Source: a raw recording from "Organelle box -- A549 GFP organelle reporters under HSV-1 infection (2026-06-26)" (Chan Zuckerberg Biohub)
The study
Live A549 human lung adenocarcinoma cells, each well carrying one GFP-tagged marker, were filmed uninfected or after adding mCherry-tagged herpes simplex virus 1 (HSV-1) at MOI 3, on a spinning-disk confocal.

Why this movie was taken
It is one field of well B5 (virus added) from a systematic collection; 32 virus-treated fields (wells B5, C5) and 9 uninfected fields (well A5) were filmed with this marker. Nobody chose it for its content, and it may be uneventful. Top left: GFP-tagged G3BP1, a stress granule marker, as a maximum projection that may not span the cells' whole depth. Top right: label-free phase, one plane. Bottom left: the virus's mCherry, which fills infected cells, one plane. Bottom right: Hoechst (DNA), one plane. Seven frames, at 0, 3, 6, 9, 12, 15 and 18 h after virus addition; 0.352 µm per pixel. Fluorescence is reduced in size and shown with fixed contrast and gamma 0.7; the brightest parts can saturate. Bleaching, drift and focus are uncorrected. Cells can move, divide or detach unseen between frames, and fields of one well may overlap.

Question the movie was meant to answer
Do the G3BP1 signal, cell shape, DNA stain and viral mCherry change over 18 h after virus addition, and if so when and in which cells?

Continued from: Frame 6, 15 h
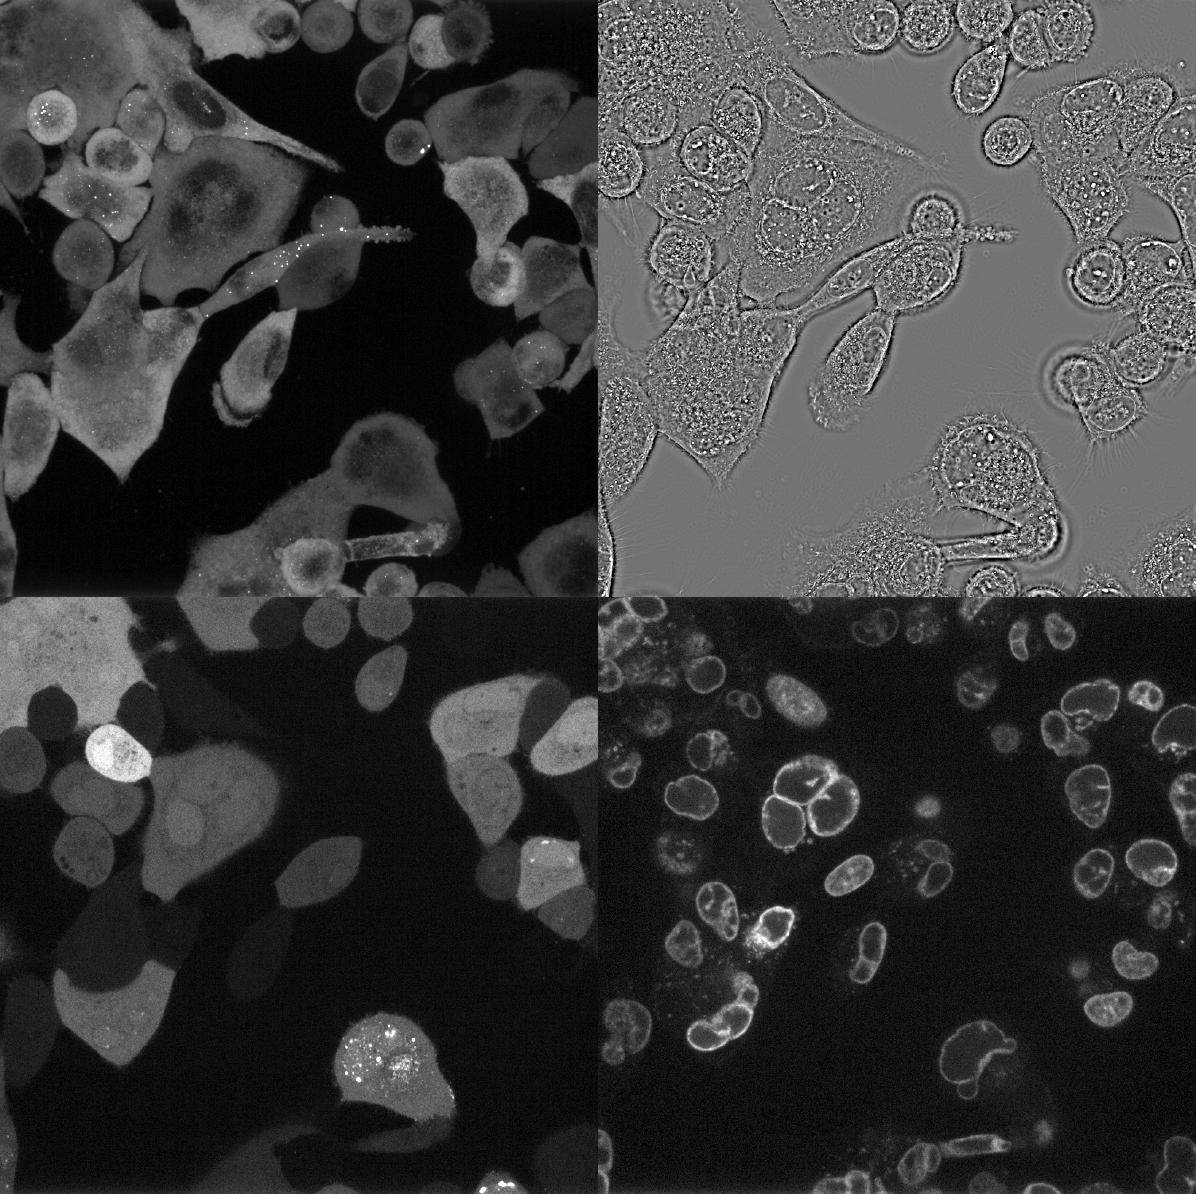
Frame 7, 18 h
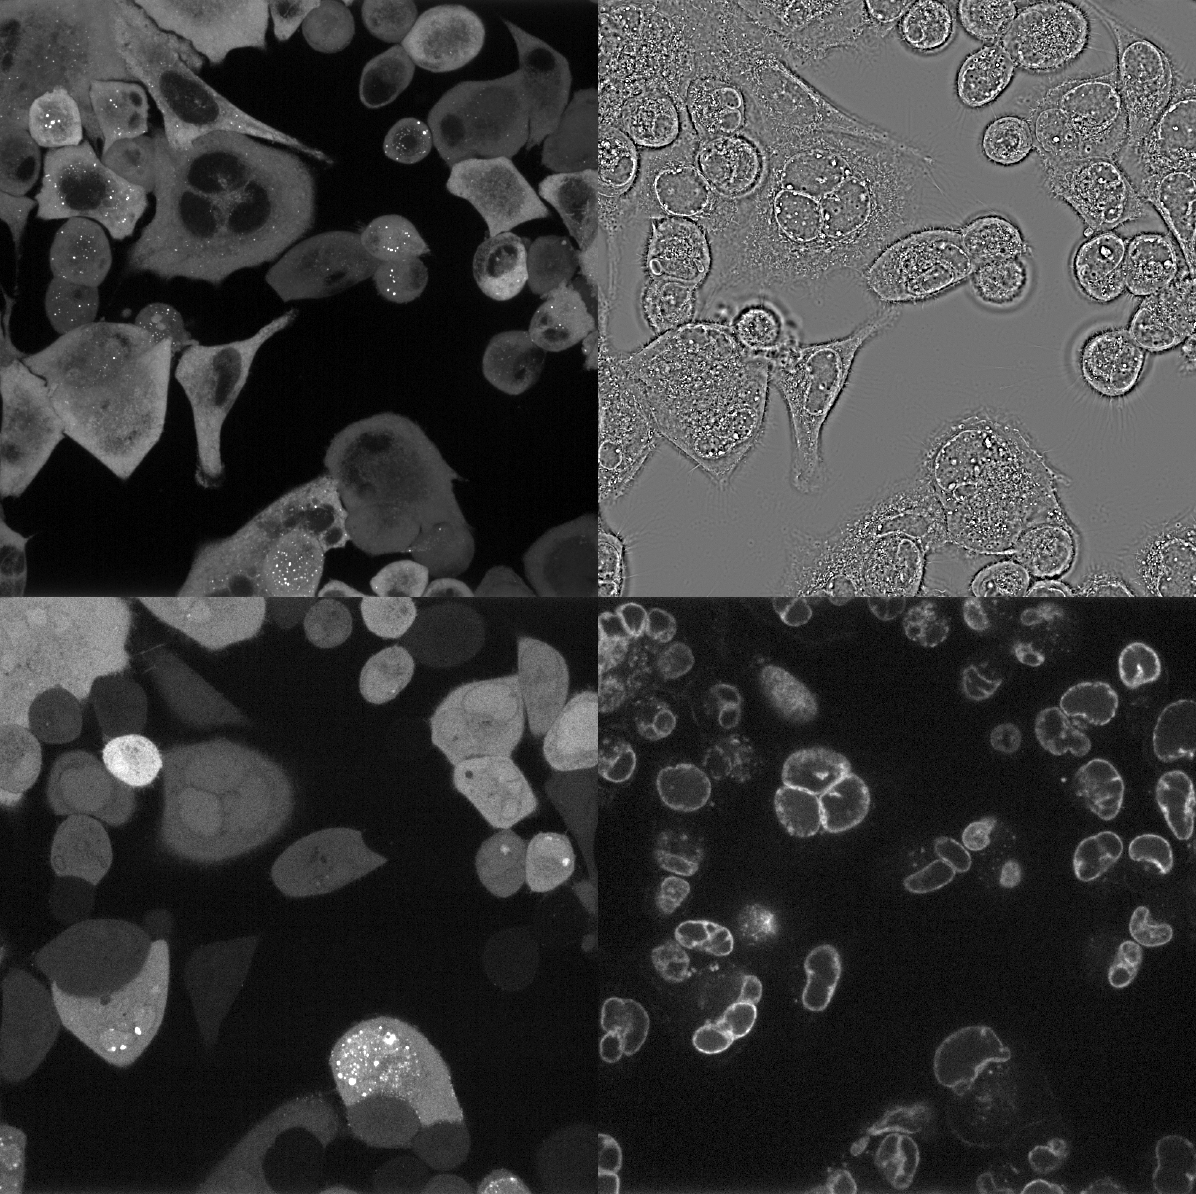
HSV-1 gene expression keeps spreading, but it no longer coincides with smooth G3BP1. The elongated upper cell is now clearly mCherry-positive, and the small cells at the top have brightened. Meanwhile, a round left-hand cell that was positive and smooth at 15 h has gained scattered granules, and the cell beside the brightest one holds more. Viral suppression is probably incomplete or fails late in some cells. Still, the strongest mCherry cells remain mostly smooth, and several granular cells stay near background, including two beside the smooth positive cell of the central pair, where the stretched cell has probably rounded up.

mCherry clumps now also appear in the lower-left multinucleate cell, inside its Hoechst-rimmed nuclei, and its sharp border with the dim neighbour persists.

The cell with the Hoechst-bright nucleus has shrunk, with blebs and blurred DNA stain, so it is probably dying; its 15 h rim may have been chromatin collapse rather than replication compartments. Other cells remain spread, so death is not general. Cells now cover about 58% of the field, down from 90%, and three quarters of measured nuclei are rimmed, whereas two uninfected fields filled in and kept evenly stained nuclei. Retraction and chromatin rims therefore most likely follow from adding virus.

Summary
HSV-1 delivers its DNA to the nucleus, expresses its genes and replicates there, while the host cell can halt translation and condense G3BP1 with stalled mRNAs. At 0 h the A549 sheet was nearly confluent, with diffuse G3BP1 and no mCherry. By 3 h cells were reshaping. At 6 h a subset formed many small G3BP1 granules, when mCherry was clear in only one cell and a few nuclei had begun to hollow. By 9 h about ten cells expressed mCherry and mostly kept smooth G3BP1, while granular cells stayed near background. Between 6 and 9 h three infected cells very probably fused with neighbours. From 12 to 18 h mCherry strengthened and spread, and clumps of it grew, mostly inside nuclei. Some granular cells lost granules and later became positive, while a few positive cells gained granules. Hoechst rims around dim interiors became the rule, probably where replication compartments displaced host chromatin. The sheet opened into gaps as cells retracted and rounded. Some later respread, and one probably died by 18 h. PKR signalling and viral suppression of granules remain inferred.

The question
Largely answered for timing, partly for cause. All four readouts change. Cell shape shifts from 3 h, with wide gaps by 9 h; cell cover falls from 90% to 58%. G3BP1 granules appear at 6 h in a minority of cells, mostly without detectable mCherry. At 9 h they are absent from the brightest mCherry areas and frequent (about 70 per 10,000 µm²) in areas near background; by 18 h the gap narrows to about 30 against 60. Typical G3BP1 brightness falls by about a third, which fits reduced synthesis or dilution; it holds steady in uninfected fields, so bleaching is unlikely. mCherry starts at 6 h and reaches most remaining cells, at very unequal levels, by 18 h. Rimmed nuclei rise from 2% at 3 h to 13% at 6 h, 37% at 9 h and 74% at 18 h. Two other virus-treated fields show the same course. Two uninfected fields spread to fill gaps, keep evenly stained nuclei and show no rise in granules, so the changes most likely follow from virus addition, though those cells began sparser in another well. Three-hour gaps and cells leaving view still hide the order of events within cells.

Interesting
1. Granules often precede or occur without mCherry. These cells may restrict the virus, be abortively infected, or respond to neighbours. The pattern is fairly sure and recurs in two other fields, the cause is not. Test with G3BP1/2 or PKR knockout, RNase L knockout, and staining for ICP4, phospho-eIF2α and poly(A) RNA, with imaging every 10 minutes.

2. Infected cells seem to fuse early, and a granular cell that fused with a hollow-nucleus cell lost its granules. Neighbours vanish as one mCherry-filled cytoplasm gains a nucleus, and another virus-treated field builds a many-nucleus cell. In the large central-left cell the nucleus most hollowed at 9 h, probably the incoming one, later holds about 10% more mCherry than the other two, which fits a head start in replication, although one focal plane could mislead. Fusion is likely, but the moment was not filmed. Test with mixed cells carrying two markers, z-stacks, ICP8 staining, viral DNA FISH and frequent imaging.

3. mCherry clumps grow mostly inside Hoechst-rimmed nuclei: in the lower-central cell and at the right from 12 h, and in the lower-left multinucleate cell by 18 h. A nuclear site argues against lysosomes as the main explanation. If the reporter is fused to a viral protein they could be assembly sites or aggregates, as with tagged VP26 [PMC3432071]. Their place is fairly sure, their identity is not. Test with VP5 and ICP8 staining, z-stacks, and free mCherry expressed without virus.

